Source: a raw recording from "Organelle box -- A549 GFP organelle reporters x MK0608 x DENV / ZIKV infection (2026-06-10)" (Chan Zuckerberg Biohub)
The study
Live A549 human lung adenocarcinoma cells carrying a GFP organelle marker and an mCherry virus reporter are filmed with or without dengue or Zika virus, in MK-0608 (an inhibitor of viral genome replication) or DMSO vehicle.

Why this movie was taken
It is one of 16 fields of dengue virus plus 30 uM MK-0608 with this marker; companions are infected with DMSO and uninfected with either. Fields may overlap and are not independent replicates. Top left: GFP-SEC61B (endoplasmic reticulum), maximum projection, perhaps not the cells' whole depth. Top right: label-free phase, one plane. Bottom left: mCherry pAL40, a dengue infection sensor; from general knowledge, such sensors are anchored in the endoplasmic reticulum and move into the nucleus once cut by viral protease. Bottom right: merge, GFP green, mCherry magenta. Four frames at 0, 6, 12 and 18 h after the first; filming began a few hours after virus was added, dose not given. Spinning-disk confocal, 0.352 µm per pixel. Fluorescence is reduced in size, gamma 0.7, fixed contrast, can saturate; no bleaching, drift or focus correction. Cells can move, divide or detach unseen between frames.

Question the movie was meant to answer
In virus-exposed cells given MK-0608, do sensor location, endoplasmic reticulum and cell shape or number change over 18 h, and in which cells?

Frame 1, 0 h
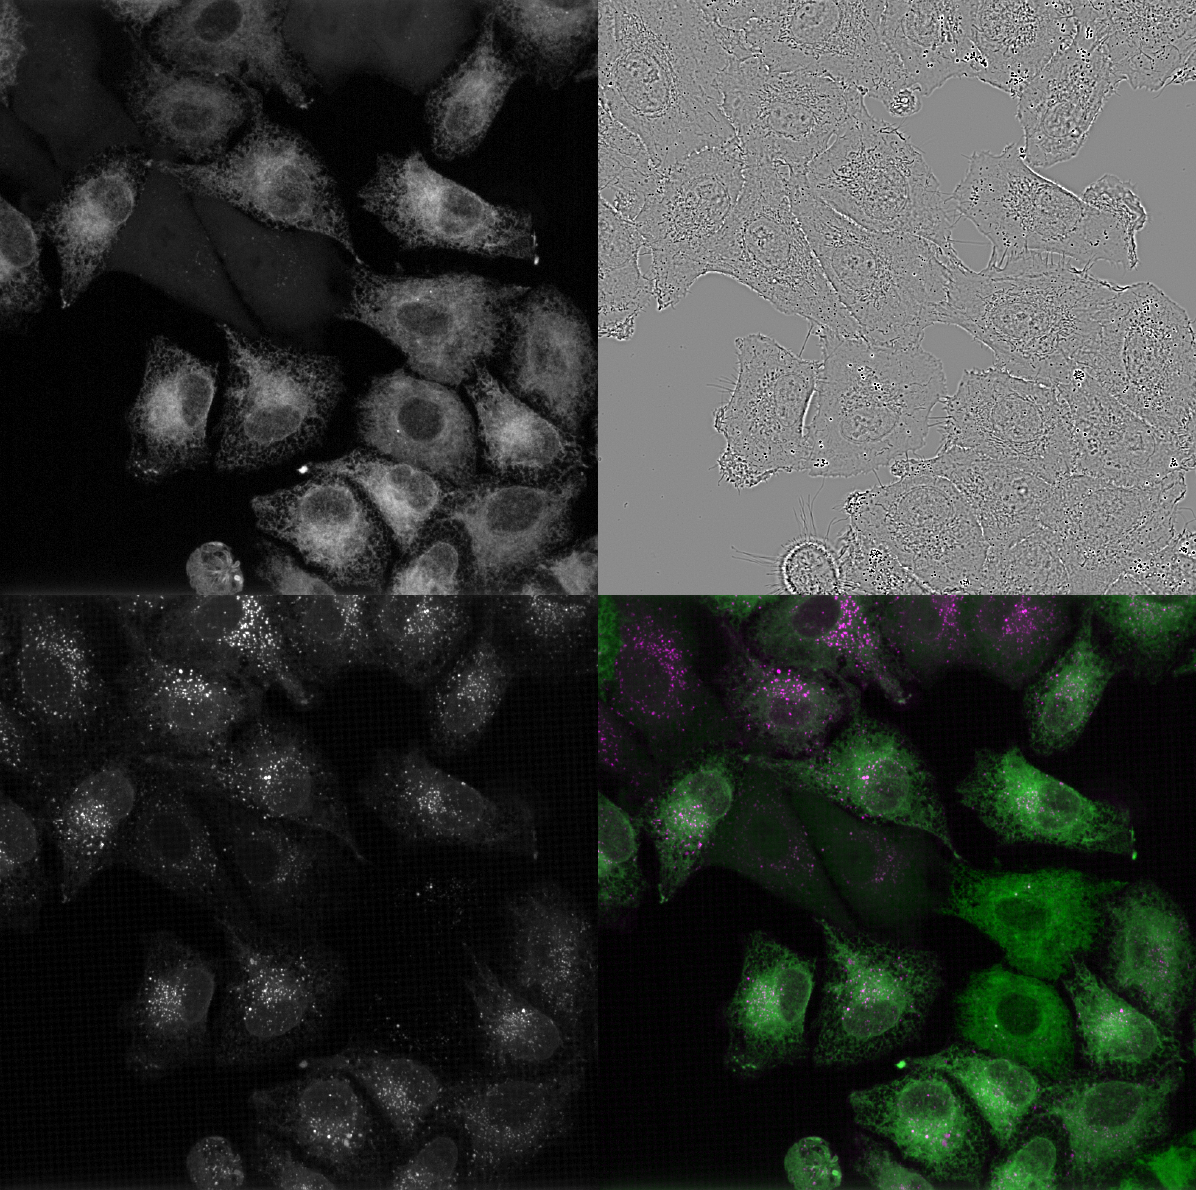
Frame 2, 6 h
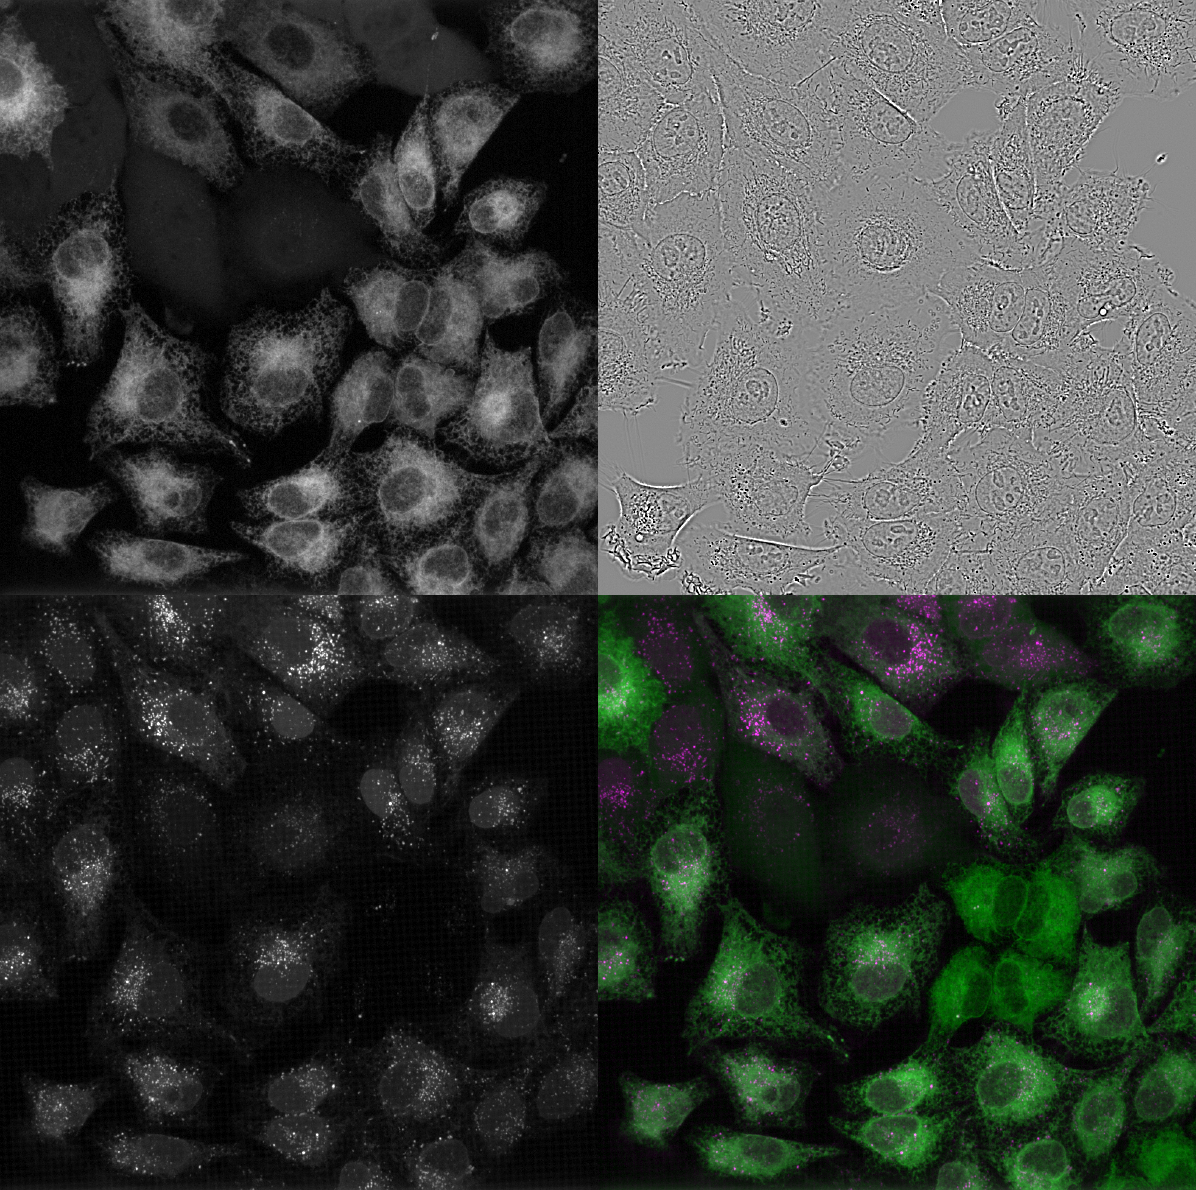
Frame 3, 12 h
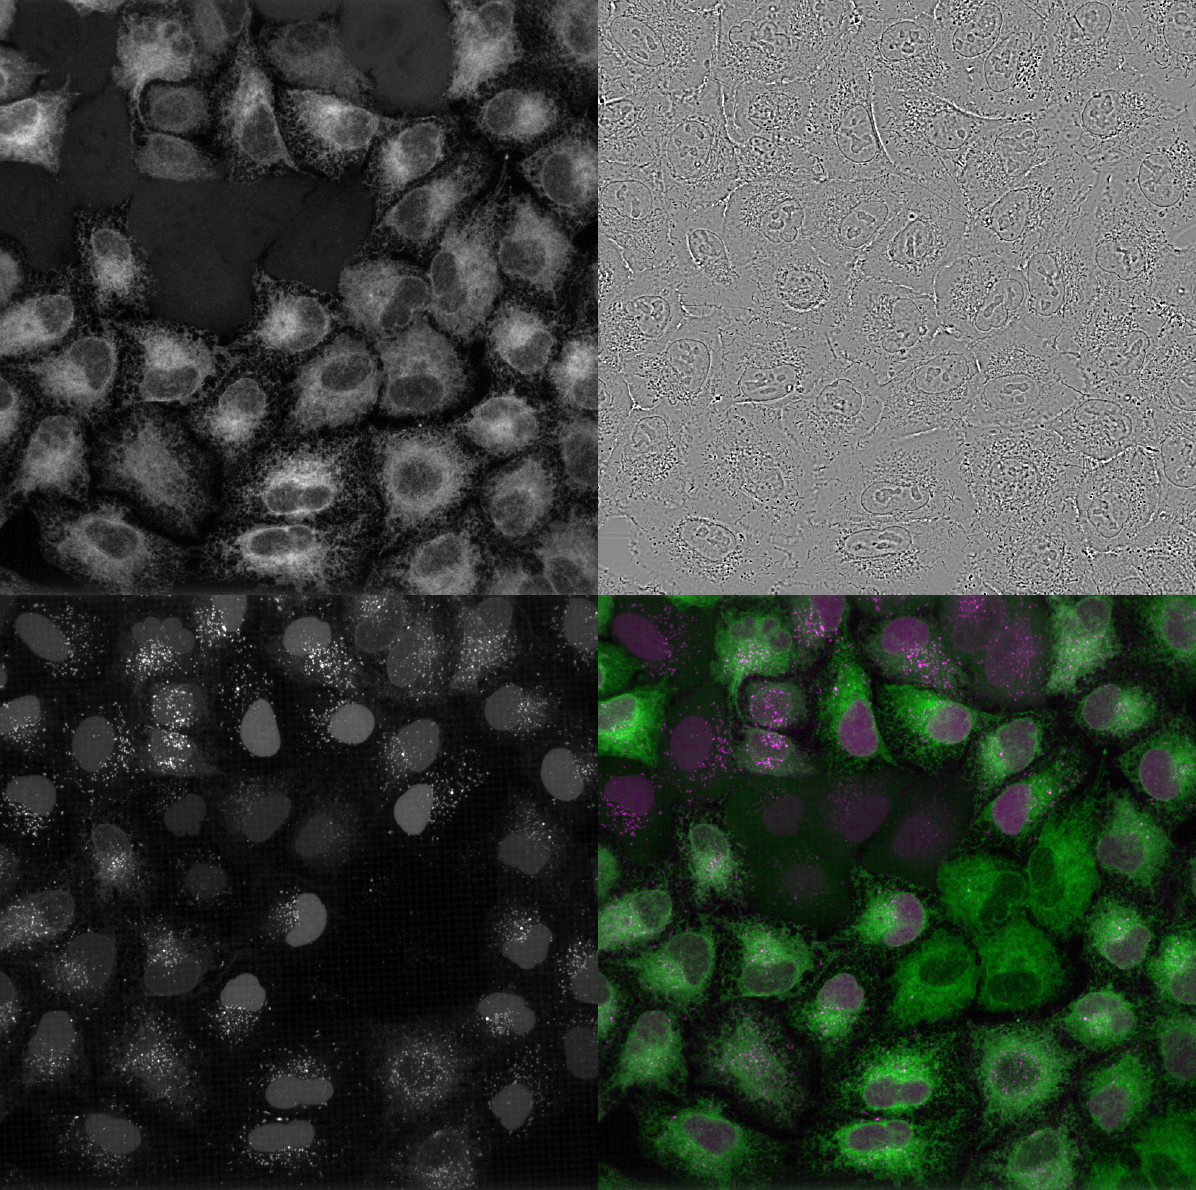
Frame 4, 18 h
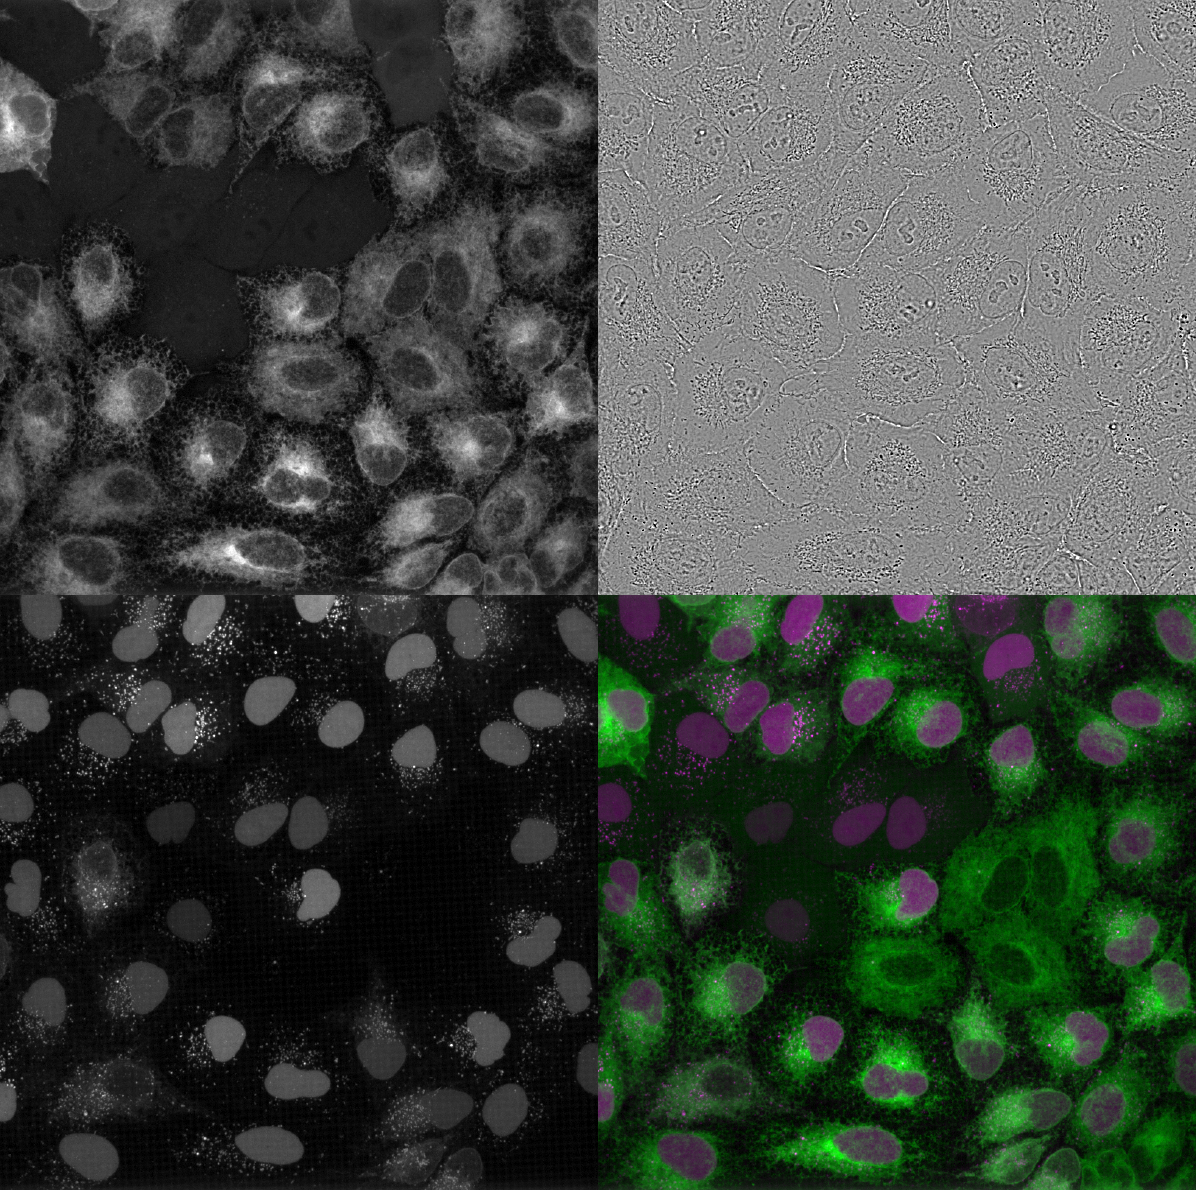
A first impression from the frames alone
Compact SEC61B patches form beside or within nuclear indentations after sensor release. A small dense SEC61B spot lies in one filled cell's nuclear indentation at 12 h and is larger at 18 h, when several other filled cells also have compact patches while their peripheral tubules persist. Release is already clear in many cells before patches become common. Flaviviruses gather ER into perinuclear replication compartments in other work, so the patches may mark replication that escapes MK-0608. ER gathered around the centrosome, or a response to viral protein alone, could look the same.

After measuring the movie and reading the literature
Dengue gathers ER beside nucleus, despite inhibitor
In all four dengue-exposed fields examined, dense clumps of endoplasmic reticulum appeared, mostly beside the nucleus and usually after the infection sensor was released; they were rare in two uninfected fields, and with the replication inhibitor MK-0608 they first appeared 6–12 hours later than in the one untreated infected field.

What is seen. SEC61B is diffuse at 0 and 6 h in the main field and forms compact bright patches, mostly beside nuclei, by 18 h. A local-contrast detector counted 0/0/1/6 patches over the four frames, 0/0/1/7 and 0/0/0/7 in two further MK-0608 fields, and 0/4/15/22 in one infected DMSO field. Two uninfected fields gave 2 blobs in 8 frames, none at 18 h. Infected fields exceed uninfected ones at 18 h under all five settings, but looser settings admit 1–5 blobs per uninfected-DMSO frame, so the few patches at 12 h under MK-0608 are weak evidence. A density-matched pair makes crowding an unlikely cause, and the drug alone gives no patch at 18 h.

Indentation is a feature of a subset: 12 of 20 patches in MK-0608 and 9 of 27 in DMSO face a dent of 1 µm or more, above chance for the same nucleus in both. Fewer dents where patches are commoner argues against patches simply bending nuclei. In one tracked cell the peak rises from 0.53 to 0.70 between 12 and 18 h; growth in area was not measured.

Release comes first in the main field: 24 GFP-positive nuclei were released at 12 h when one patch was present. Across three MK-0608 fields 3 of 66 released cells had a patch at 12 h and 24 of 110 at 18 h; in DMSO 4 of 15, 15 of 39 and 23 of 39 at 6, 12 and 18 h. First patches appear 6–12 h later with the drug. The comparison is limited: one well per arm, one DMSO field, uncertain early release calls, no deficit in the cells with brightest nuclear sensor, similar median patch areas, and 13% against 18% at a stricter cut. Cell-level p values are descriptive.

What is inferred. These are most likely the known perinuclear ER compartments of flavivirus infection. Escape from the drug is plausible, given quoted EC50 values of 5–15 µM, but untested: nonstructural proteins can remodel ER without RNA replication in related viruses, and aggresome-like clusters at the centrosome occur in A549 cells. The maximum projection could exaggerate ER stacked in a notch; the same projection in uninfected fields makes it an unlikely sole cause.

What is known. The record has no paper. The compartment with its bean-shaped nucleus, including for DENV-2, its live formation and sensor with perinuclear ER are in print. Only the live comparison under a nucleoside inhibitor was not found. Replicate wells and doses, stained for dsRNA, NS3 and pericentrin, would decide it.

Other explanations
1. ER remodelled by viral protein with little RNA replication, about 25%. For: TBEV NS proteins remodel ER without RNA replication; ZIKV NS3 alone gathers ER beside the nucleus. Against: needs enough protein from input or barely amplified RNA. Not separable here.
2. Aggresome or ER drawn to the centrosome as a response to infection, about 12% as sole cause. For: position in nuclear dents, some star-like; WNV/ZIKV aggresome-like clusters at the MTOC in A549. Not exclusive of a replication compartment; no centrosome marker.
3. Normal centrosomal ER, crowding or rounding, about 5%. Against: 7 blobs at 18 h in D1_3 against 0 in a density-matched uninfected field. For: 2 blobs in 8 uninfected frames, more with loose settings.
4. Projection or display artefact as sole cause, about 3%. GFP is a maximum projection and no z data exist here, so ER stacked higher in a notch or in a thicker cell could brighten a spot and may exaggerate some patches. Against: the same projection and contrast gave 0 at 18 h in uninfected fields, which also contain notched nuclei. Few saturated pixels (0 and 21 in main frames 3 and 4), though D1_3 at 18 h had 329 and C1_6 at 12 h 556. Six-hour sampling cannot place onset more finely.
5. Drug alone, <2%: no blob at 18 h in uninfected MK-0608, most in infected DMSO.

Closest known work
Nearest: PMC8699624 (opened; passages): ZIKV condenses ER into a viroplasm beside the nucleus, with a concave 'bean-like' nucleus and the centrosome at its core; DENV-2 forms similar ones, apparently more slowly. Same patch and dent; SNB19 cells, no polymerase inhibitor in passages seen.
PMC10754076 (opened; passages): live imaging of ER concentrating into perinuclear main replication compartments; mainly ZIKV, DENV in a supplementary figure whose text suggests the same structure; inhibitors there are bortezomib and TVB-2640.
PMC9640912 (opened; passages): live dengue protease sensor entering the nucleus from about 8 h, correlated with perinuclear ER intensity across time; no MK-0608 seen.
PMC13288479 (opened; passages): aggresome-like clusters at the MTOC in A549 with WNV/ZIKV.
PMC13517270 (opened) and PMC6714791 (opened): ZIKV NS3 alone, or TBEV NS proteins without RNA replication, remodel ER.
PMC4862633 (opened): 7DMA potency; no ER imaging seen.
PMC11271582 (opened; passages): a dengue NS4B inhibitor blocks replication organelle formation.
Left as new: only the live timing of ER condensation against sensor release under a nucleoside inhibitor, and that rests on one well per arm.

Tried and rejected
First nuclear segmentation called cytoplasmic puncta 'filled nuclei' in uninfected fields (18–28 per frame); replaced by a stricter rule, which still checks per uninfected frame, probably false, so released counts at 0–6 h are unreliable in every arm, including the 4/15 in DMSO. First concavity score was biased upward by a local maximum; redone against the whole boundary. If patches bent nuclei, DMSO, with more patches, should show more dents; it shows fewer (9 of 27 against 12 of 20), which counts against that reading. 'Larger in DMSO' was dropped: medians are about equal. Nuclear mCherry as an infection clock was rejected. Four GFP-positive, sensor-negative cells had no patch (0 of 4; maximum ratio 1.63–1.86); too few, perhaps one clone.

